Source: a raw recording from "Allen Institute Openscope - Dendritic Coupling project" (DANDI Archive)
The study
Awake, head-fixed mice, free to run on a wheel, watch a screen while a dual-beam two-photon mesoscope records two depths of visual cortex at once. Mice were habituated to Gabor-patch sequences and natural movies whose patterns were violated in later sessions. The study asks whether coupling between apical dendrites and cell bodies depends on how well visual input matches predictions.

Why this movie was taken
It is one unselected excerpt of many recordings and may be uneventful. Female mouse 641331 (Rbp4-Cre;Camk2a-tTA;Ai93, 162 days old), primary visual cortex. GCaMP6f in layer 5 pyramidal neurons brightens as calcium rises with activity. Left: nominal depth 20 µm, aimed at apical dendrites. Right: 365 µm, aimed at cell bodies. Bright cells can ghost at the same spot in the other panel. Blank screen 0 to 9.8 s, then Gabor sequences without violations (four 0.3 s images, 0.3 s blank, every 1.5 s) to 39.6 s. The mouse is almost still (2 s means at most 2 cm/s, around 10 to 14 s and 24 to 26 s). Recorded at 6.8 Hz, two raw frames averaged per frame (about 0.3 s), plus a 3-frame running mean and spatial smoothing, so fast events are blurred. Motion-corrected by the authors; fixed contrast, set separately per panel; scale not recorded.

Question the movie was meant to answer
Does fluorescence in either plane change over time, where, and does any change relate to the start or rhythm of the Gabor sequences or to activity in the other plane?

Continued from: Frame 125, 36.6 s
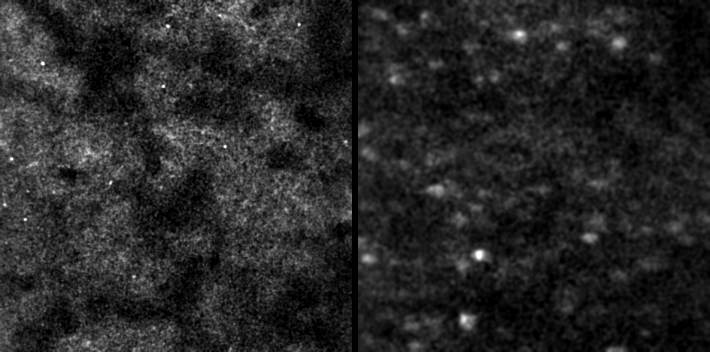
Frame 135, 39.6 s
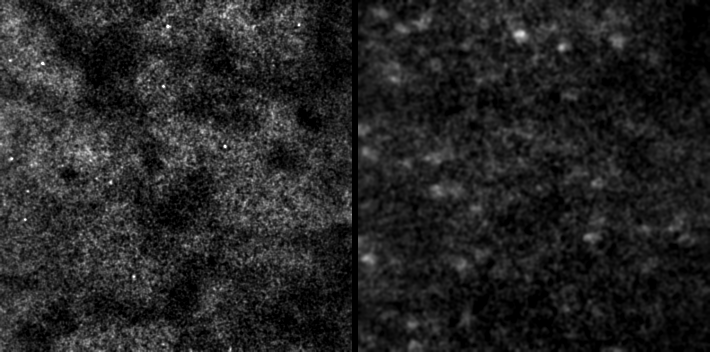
An apical tuft dendrite and one layer 5 soma become strongly active together in the nineteenth Gabor sequence (from about 36.8 s), as the previous bursters fall quiet. One of those drops steeply by 37.2 s while its dim neighbour barely changes; the other clears its calcium more gradually.

A soma near the upper edge, steady at 37.2 s, is intense by 37.5 s and brightest around 38.1 s, probably from sustained bursting. A long, branched superficial dendrite, faint beforehand, brightens over the same frames, along with a few short, separate segments. It lies off the soma's matching spot, so ghosting is unlikely. The dendrite is fading by 38.4 to 38.7 s, while the soma is still bright; the soma is back to its earlier level by 39.3 s. Thin dendrites may clear calcium faster, or the soma may simply have kept firing. The same soma and parts of this branched dendrite also rose together at 34.5 s, but the soma's bursts near 11 and 29 s had no clear partner there, so shared input remains possible. The long dendrite of 17 to 20 s also brightens, near 38.1 to 38.4 s.

The twentieth sequence (from about 38.3 s) evokes no new group. Across the movie, activity changes in both planes and sometimes overlaps, without a consistent Gabor rhythm.

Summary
Layer 5 pyramidal neurons receive mostly feedforward input near the cell body and feedback on the apical tuft. Spikes, and tuft calcium events from local or back-propagating spikes, raise calcium that GCaMP6f reports. On the blank screen, single somata fired spontaneously, notably at 2.4 to 3.0 s and 5.3 to 5.6 s, then cleared their calcium over about 0.5 to 2 s. After the Gabors began at 9.8 s, both planes brightened diffusely and a sparse group of somata rose from 10.3 to 11.2 s. Activity then moved between individual cells and small groups, at about 13.9, 20.1, 25.4 and 34.5 s, while most cells changed little. Tuft activity was organised by branch. One set of scattered segments lit up together at about 10.3, 25.4, 30.4 and 34.5 s. A long dendrite with a short companion fired near 17.0, 18.5 and 20.0 s, and the long one again, more weakly, at 31.6 to 32.2 and 38.1 s. Others fired once, at 14.5 to 15.1 and 26.3 s. These were reversible bouts, not a steady rise. No visible trunk links a tuft branch to its parent soma.

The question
The movie answers the question partly. Fluorescence clearly changes in both planes: in scattered somata (compare 12.1, 20.1 and 31.3 s) and in thin superficial segments (20.1 and 30.4 s, nearly absent at 39.6 s). Activity broadened near Gabor onset (10.3 to 11.2 s), but there was only one onset, slight movement accompanied it, and spontaneous bursts had already occurred. No consistent 1.5 s rhythm appeared in cells or branches: the long dendrite fired late in the fifth, sixth and seventh sequences, but skipped most others. Averaged over each plane, signal was slightly lower just after sequence onset and higher about 0.6 to 1.2 s later, a borderline effect. The planes rose together at 14.8, 25.4, 34.5 and 38.1 s, while tuft branches fired with few bright somata at 32.2 s. The recurring tuft set shared its time course with three dim deep bodies, beyond chance alignment and not at matching spots. Coupling or shared input is therefore supported for a few cells but not proven. Bright somata do leave faint ghosts in the superficial plane, though most thin segments lie elsewhere. Diffuse brightness also varies together in both planes, so a common imaging change may contribute to it.

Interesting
First, the same widely spaced tuft segments fired together four times, with and without movement. They could be branches of one tuft, or several tufts sharing feedback. In other V1 recordings, branches of one tuft were highly correlated and only about 3% of transients were branch-specific (PMC6974354), which favours whole tufts over local spikes. I am confident in the repeats, but not in the cause. Sparse labelling, with fast imaging of one neuron's soma, trunk and tuft, would test it.

Second, touching or neighbouring somata often fired separately (5.6, 17.1 and 30.4 s), suggesting that neighbours differ in inputs or tuning. I am confident in the separate time courses, but not their cause. Repeated single-image trials and paired recordings could test tuning and shared input.

Third, dendritic signals sometimes faded before those of somata that had risen with them (27.2 and 38.4 to 38.7 s). Thin branches may clear calcium faster through their larger surface-to-volume ratio, or somata may simply have kept firing. My confidence is low, as pairs are unidentified. Unsmoothed line scans of an identified neuron during evoked spike trains would separate these.

